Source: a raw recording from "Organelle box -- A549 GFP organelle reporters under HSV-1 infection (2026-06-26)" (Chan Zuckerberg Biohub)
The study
Live A549 human lung adenocarcinoma cells, each well carrying one GFP-tagged organelle marker, are left uninfected or given mCherry-tagged herpes simplex virus 1 (HSV-1) at MOI 3 and imaged by spinning-disk confocal.

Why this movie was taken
It is one of many fields in a collection following organelle markers during infection, and was not chosen for what it shows. This field is from infected well B2; other fields with this marker come from wells B2 and C2 (infected) and A2 (uninfected). Top left: GFP-tagged H2BC21, a chromatin marker, as a maximum projection that may not span the cells' whole depth. Top right: label-free phase, one plane. Bottom left: the virus's mCherry, which fills infected cells, one plane. Bottom right: Hoechst (DNA), one plane. There are only 7 frames, at 0, 3, 6, 9, 12, 15 and 18 h after virus was added; cells can move, divide or detach unseen between them. 0.352 µm per pixel. Fluorescence is shown at fixed contrast with gamma 0.7, and the brightest parts can saturate. Bleaching, drift and focus are not corrected.

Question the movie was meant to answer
Do chromatin, cell shape and the viral mCherry signal change over 18 h after virus is added, and if so when and in which cells?

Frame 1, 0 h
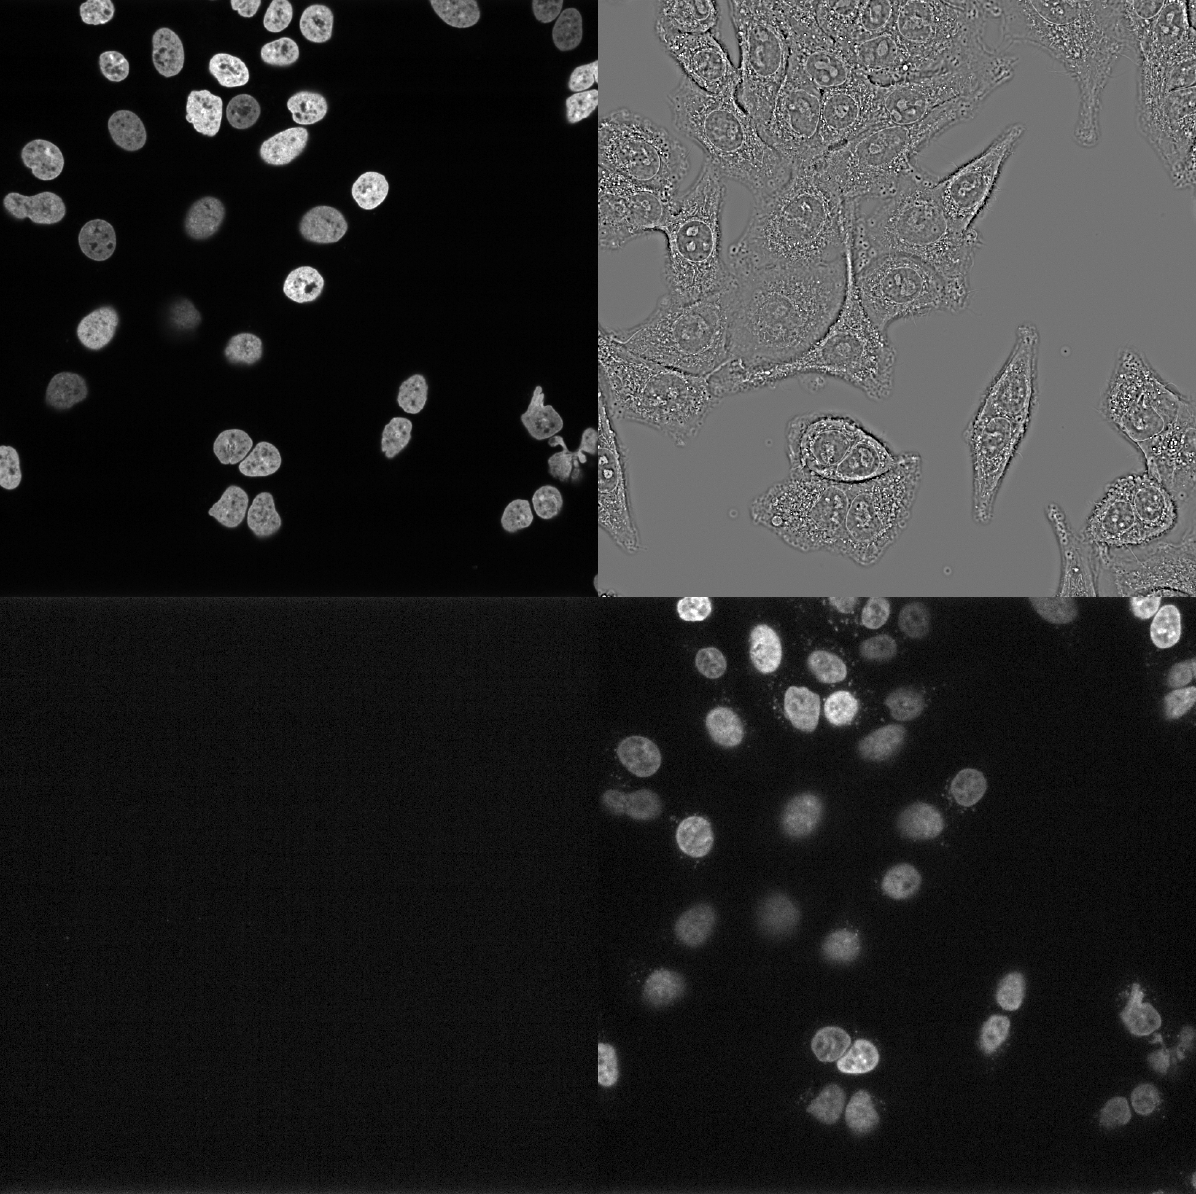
These A549 lung carcinoma cells are at the start of an HSV-1 infection that will play out largely inside their nuclei. H2BC21-GFP is built into nucleosomes, so it reports how host chromatin is packed, while Hoechst reports DNA. In other work, HSV-1 capsids travel along microtubules to nuclear pores and release their DNA into the nucleus. Replication compartments then grow there, pushing host chromatin toward the nuclear edge, and infected cells later round up. Because mCherry fills a cell only after the viral genome is expressed, it should lag behind entry. At MOI 3, random delivery would leave about 5% of cells without an infectious particle, so most could eventually turn positive.

At 0 h the cells look like a healthy, subconfluent epithelial culture: spread and adherent, some in sheets and others isolated and spindle-shaped, with no mCherry above background. Their nuclei are in interphase, with mottled chromatin interrupted by H2B-poor holes that fit the nucleoli visible in phase. Brightness differs between nuclei, probably from unequal H2B expression and depth. Closely paired nuclei suggest recent divisions or binucleate cells. A few nuclei near the right edge are already lobed or fragmented, too early to blame on viral replication; they probably reflect the genome instability of this cancer line.

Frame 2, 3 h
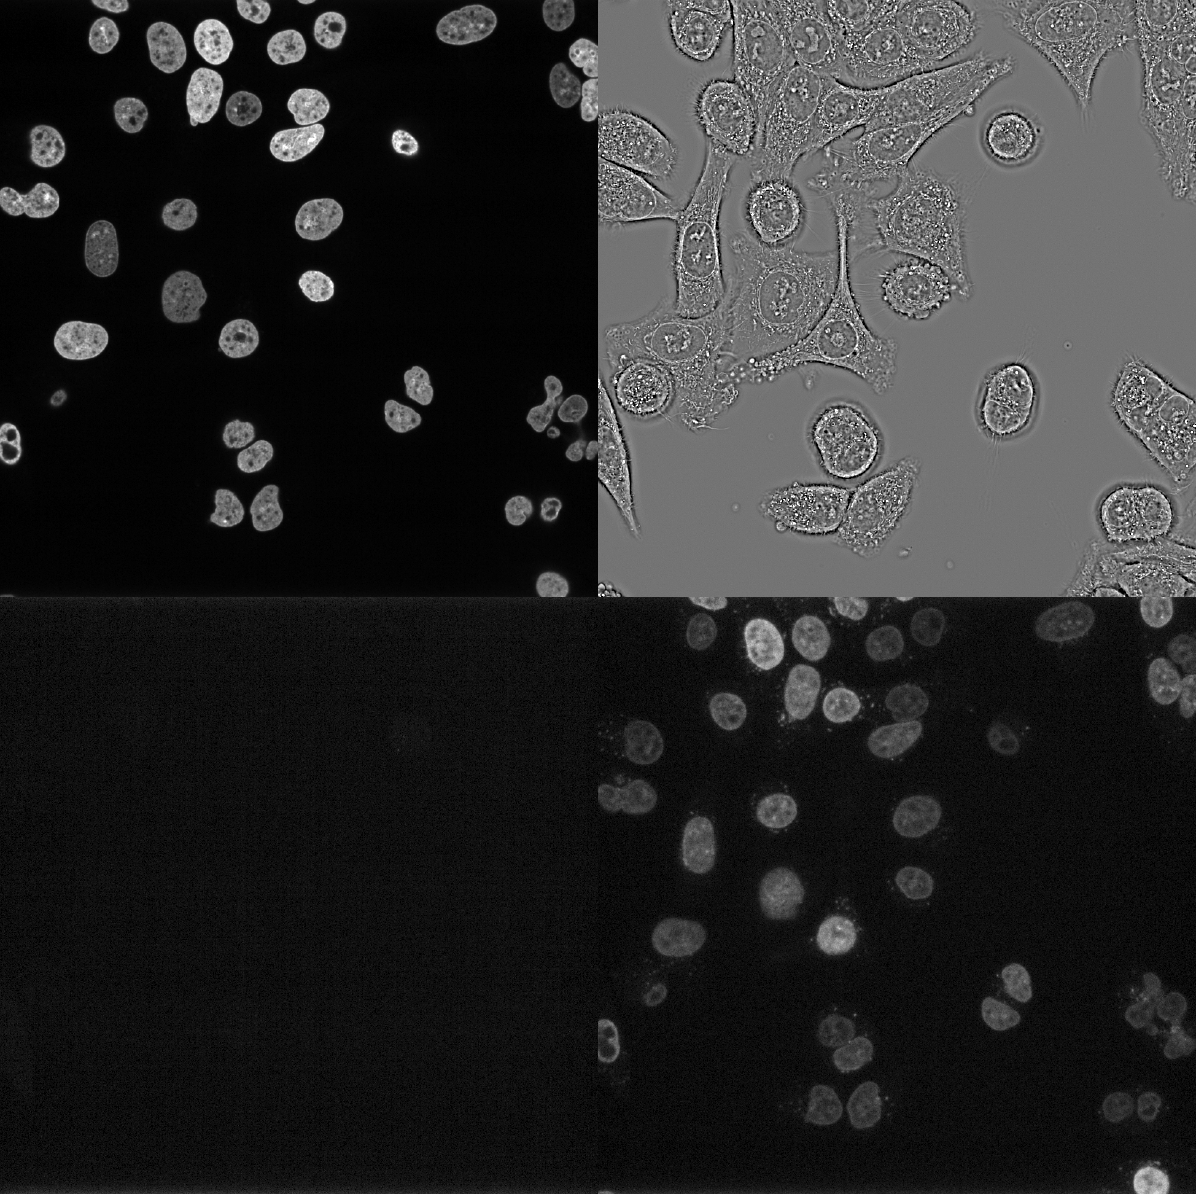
Infection has begun to change the cells before most make detectable mCherry. About nine outlines, three of them holding two nuclei, are now drawn in and rounded, while many neighbours stay spread. Their nuclei have no condensed chromosomes, so this is not mitotic rounding. Uninfected wells stay spread and even cover more area over the same three hours, so it is probably early virus-induced loss of adhesion and cytoskeletal tension rather than a reaction to imaging. In the right-hand pair a partition runs between the nuclei, favouring two abutting cells over one binucleate cell.

The isolated spindle cell beside the sheet appears to have become one of these round cells. It has the clearest mCherry, still barely above background, and its smaller nucleus has a large H2B-poor space. The still-elongated cell at the left edge is faintly positive too, and its nucleus has two cavities ringed by H2B and Hoechst, so there chromatin change and viral expression come without rounding. Two rounded outlines, one at the sheet's left margin and the lower pair, carry only a trace of mCherry over mottled nuclei. One nucleus of the lower-right pair also has ringed cavities. These fit early viral replication compartments displacing host chromatin, but enlarged nucleoli are possible without a viral marker. The very small nucleus in the rounded left-hand cell may be partly outside the imaged depth. Most other nuclei keep mottled interphase chromatin, so infection is progressing asynchronously.

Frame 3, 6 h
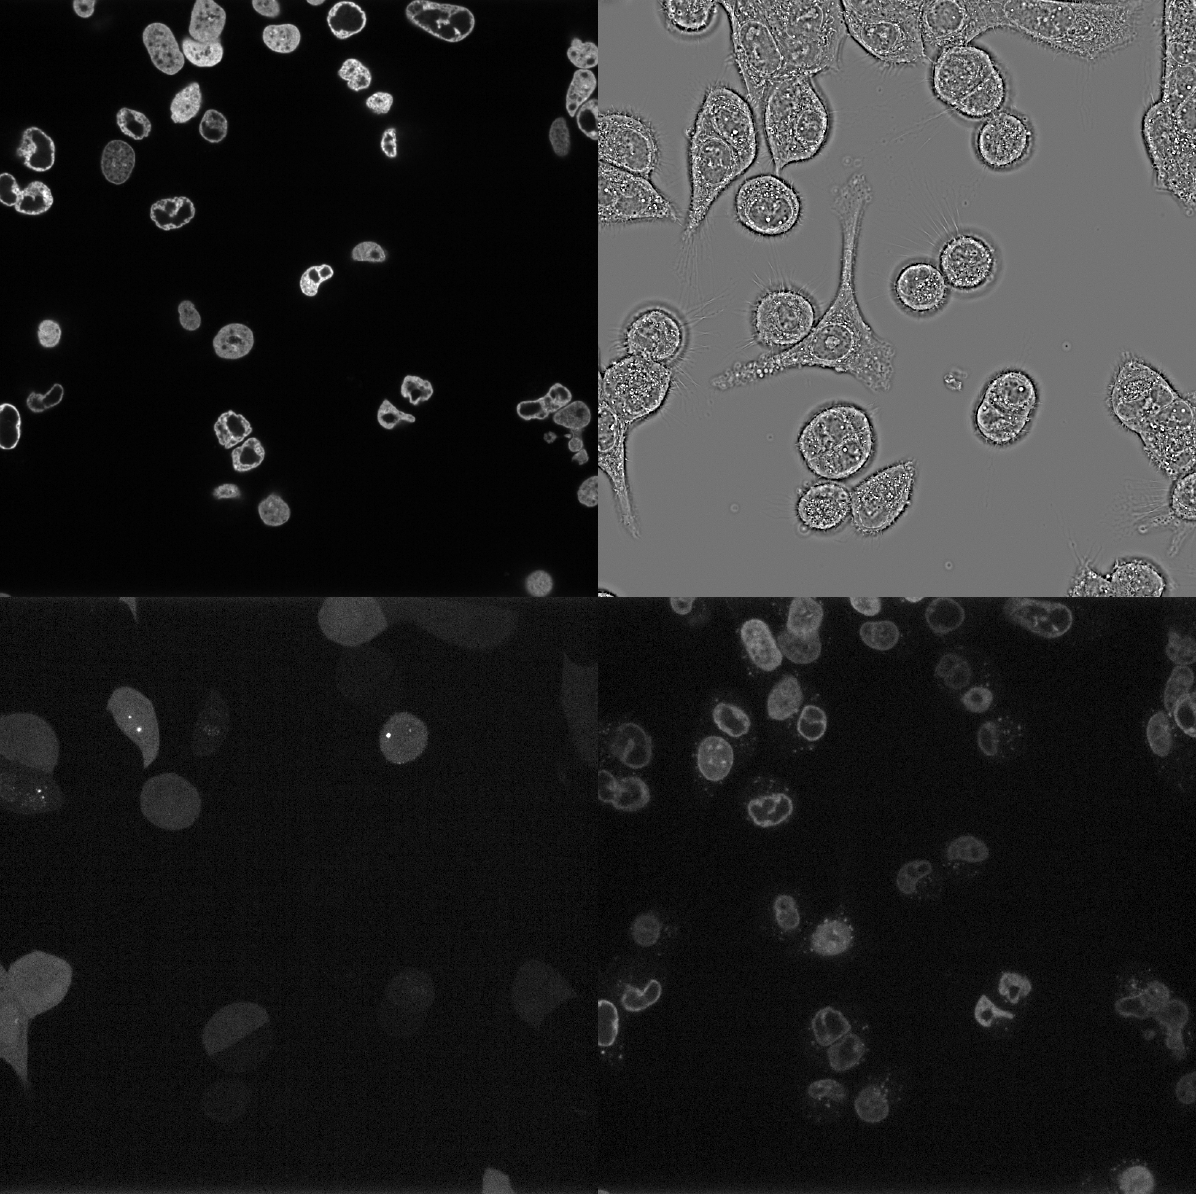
Viral replication probably now dominates many nuclei. H2B and Hoechst have withdrawn from large spaces into thin or clumped rims, as expected when replication compartments displace host chromatin. The left-edge nucleus supports this: its two cavities have become one, probably by merging, and its cell's mCherry has risen from faint to clear.

About twenty cells now show mCherry at unequal levels, several over cavitated nuclei, so many more cells have reached viral gene expression. Yet a rounded central cell has clear cavities with only a trace of mCherry, no more than its mottled neighbour, suggesting that chromatin remodelling can precede a readily visible reporter signal. A few positive cells contain bright mCherry puncta of unknown nature.

The cells make their largest retreat from the substrate in this interval: the area they cover falls from about 57% to 46% of the field, while it rises in uninfected wells. More have rounded, some leaving fine retraction fibres, as interphase cells do in other work when adhesion is partly lost (PMC10165398). A few rounded cells lack both cavities and mCherry, so rounding does not simply track either. The spread triangular cell keeps mottled chromatin and remains negative. The rounded lower pair contains two mCherry levels divided by a straight border, so it is two abutting cells.

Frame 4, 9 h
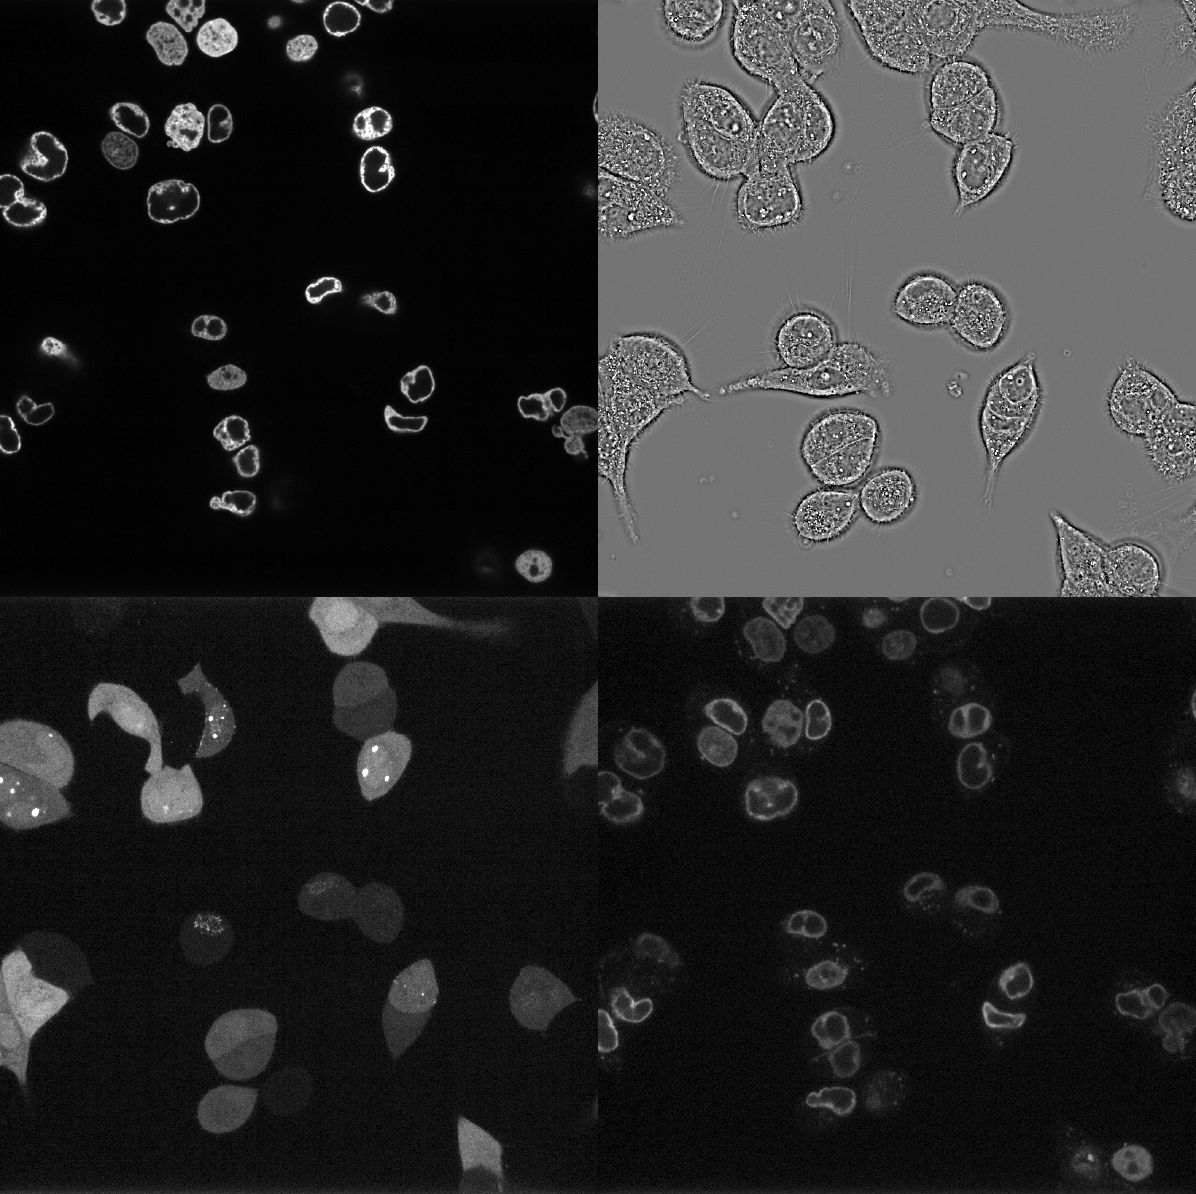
Replication probably now occupies most nuclei, as late-starting cells catch up and mCherry rises. The rounded central cell that had cavities with only a trace of mCherry is now plainly though dimly positive, its chromatin a thin ring around one larger space, so a readily visible reporter lags chromatin displacement in this cell. The round cell above the triangular one had neither sign at 6 h and now has two cavities and faint mCherry. Here rounding came first.

Several cells carry mCherry puncta lying over their nuclei, some fine and clustered, others few and large. They could be viral protein assemblies, but one plane cannot prove that they are intranuclear.

Rounding is not a one-way step: the right-hand pair has re-extended into a spindle, while the triangular cell has withdrawn its long process yet keeps mottled chromatin and no detectable mCherry. The rounded cell below it on the right has almost lost H2B signal, probably because its nucleus rose out of the imaged depth. About 30 nuclei can be counted, against 36 at 6 h; some have moved out of depth, and others may have left the field or detached unseen.

Sharp mCherry steps in several more paired outlines, including the right-hand spindle, show that these are abutting cells whose cytoplasms remain separate.

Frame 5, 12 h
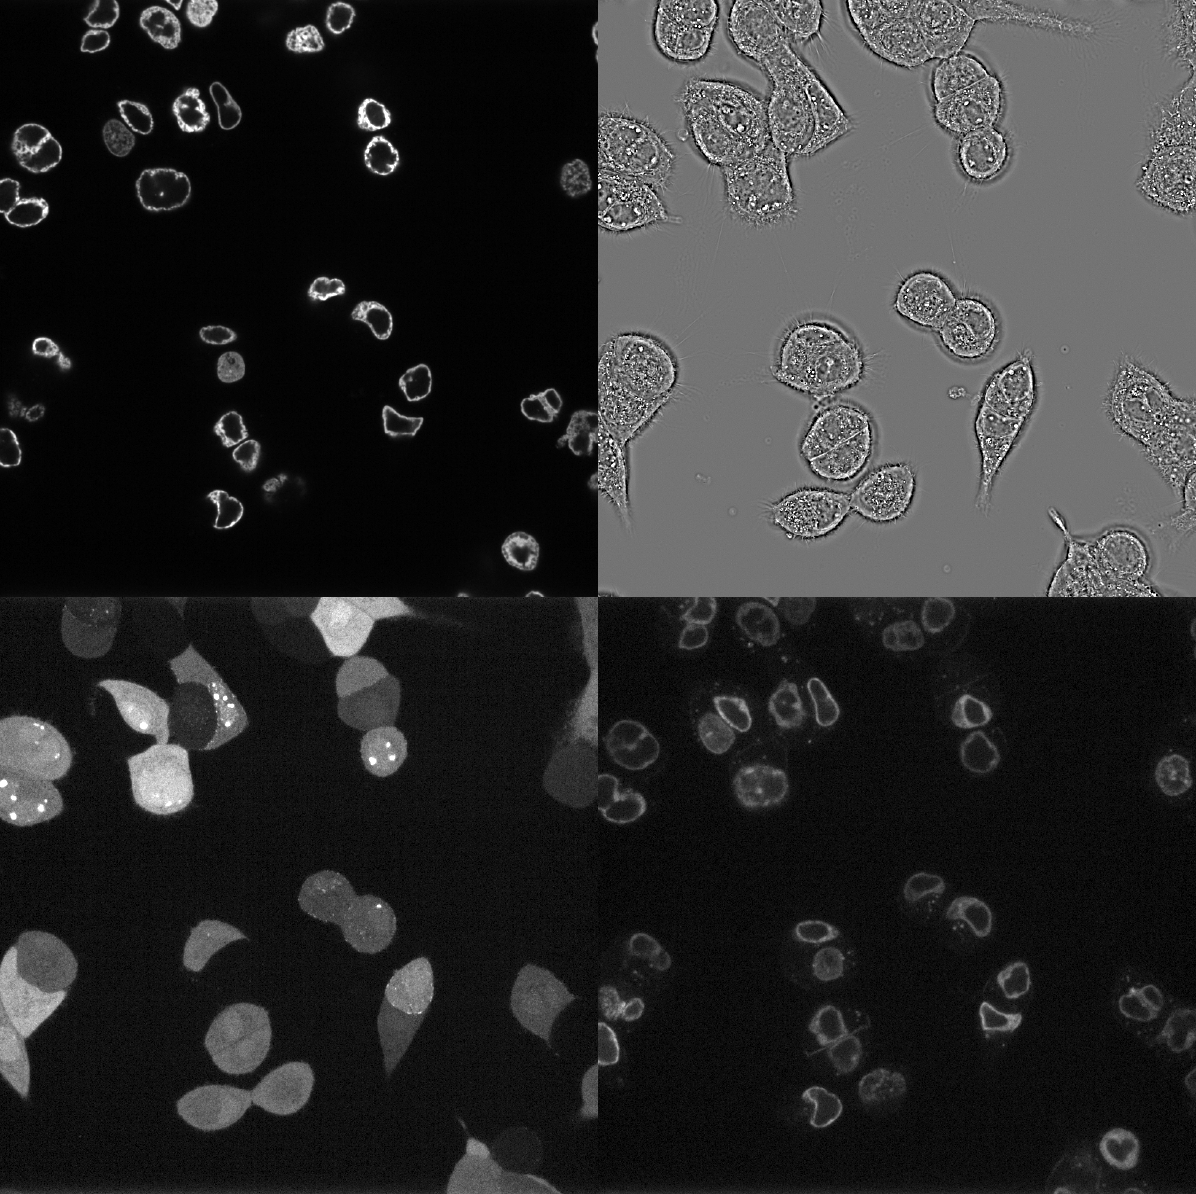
The slowest cells are now catching up, so the spread in mCherry probably reflects staggered starts more than fixed differences between cells. The rounded lower-right cell, barely positive at 9 h, now matches its neighbour. Its H2B is partly visible again, supporting the idea that its nucleus had left the imaged depth. The pair above it has nearly equal mCherry too, but their border remains, favouring parallel expression over fusion.

Cavities opened or enlarged in a mottled nucleus in the upper sheet and in the lower-right nucleus as both cells became faintly positive. In the cell above the former triangular one, two cavities became one and most fine puncta vanished, through dispersal or a focus change. It is now a crescent pressed against the former triangular cell, which has rounded but stays mottled and negative. A mottled nucleus in the sheet also remains negative; these cells may be late or uninfected.

Large puncta persist elsewhere. In the round cell below the upper-right pair, three lie inside the Hoechst rim and match refractile bodies in phase, favouring dense assemblies within the nucleus. Fine spots, present at a few cell edges at 9 h, now follow more of them, possibly viral material gathering at contacts.

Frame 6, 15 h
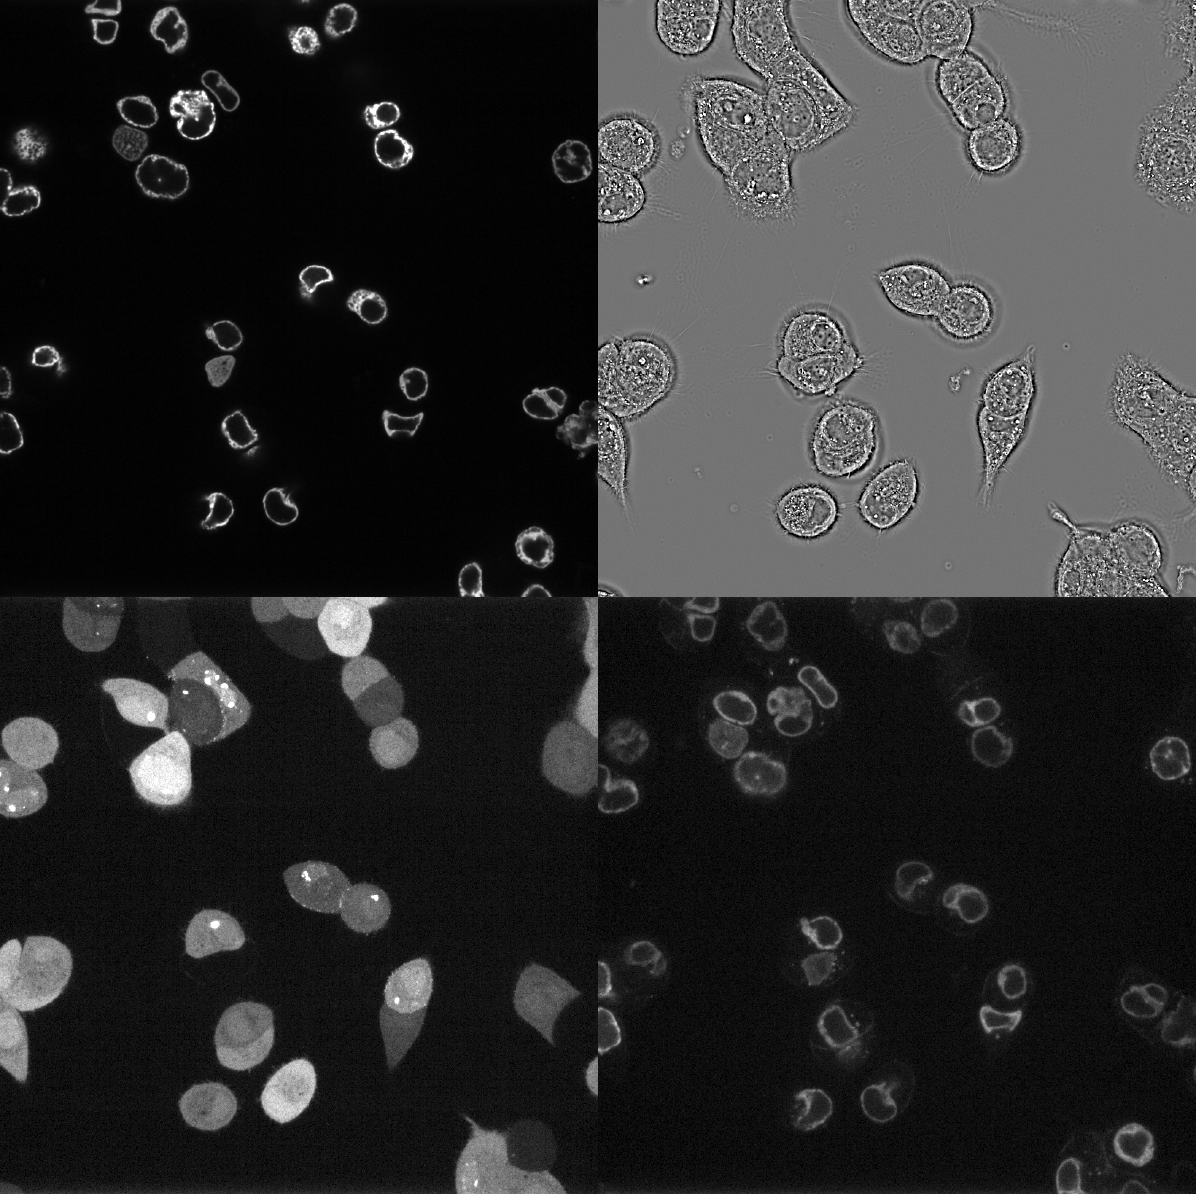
Late-starting nuclei continue to remodel: the right-edge nucleus, mottled at 12 h, now has chromatin at its rim with a few strands across a cleared interior, as its cell's mCherry roughly triples. In the sheet, one clumped nucleus has enlarged its cleared space into one large cavity, probably an expanding replication compartment, while its cell's mCherry doubles.

The mCherry puncta are changeable. The round cell below the upper-right pair has lost its three large ones, and the matching refractile bodies, while Hoechst, also a single plane, still cuts its nucleus, favouring dispersal. The upper left-edge cell lost its puncta too, but its blurred chromatin allows a focus change. The cell above the former triangular one gained one large punctum, and the central pair's have clustered.

The lower pair has separated, and its right cell is now brighter, with a fully visible H2B ring, so its nucleus had indeed left the imaged depth. Its left-hand neighbour rounded, while one central cell re-elongated. The former triangular cell, its nucleus now wedge-shaped, and the mottled sheet cell remain negative, increasingly suggesting that they escaped productive infection.

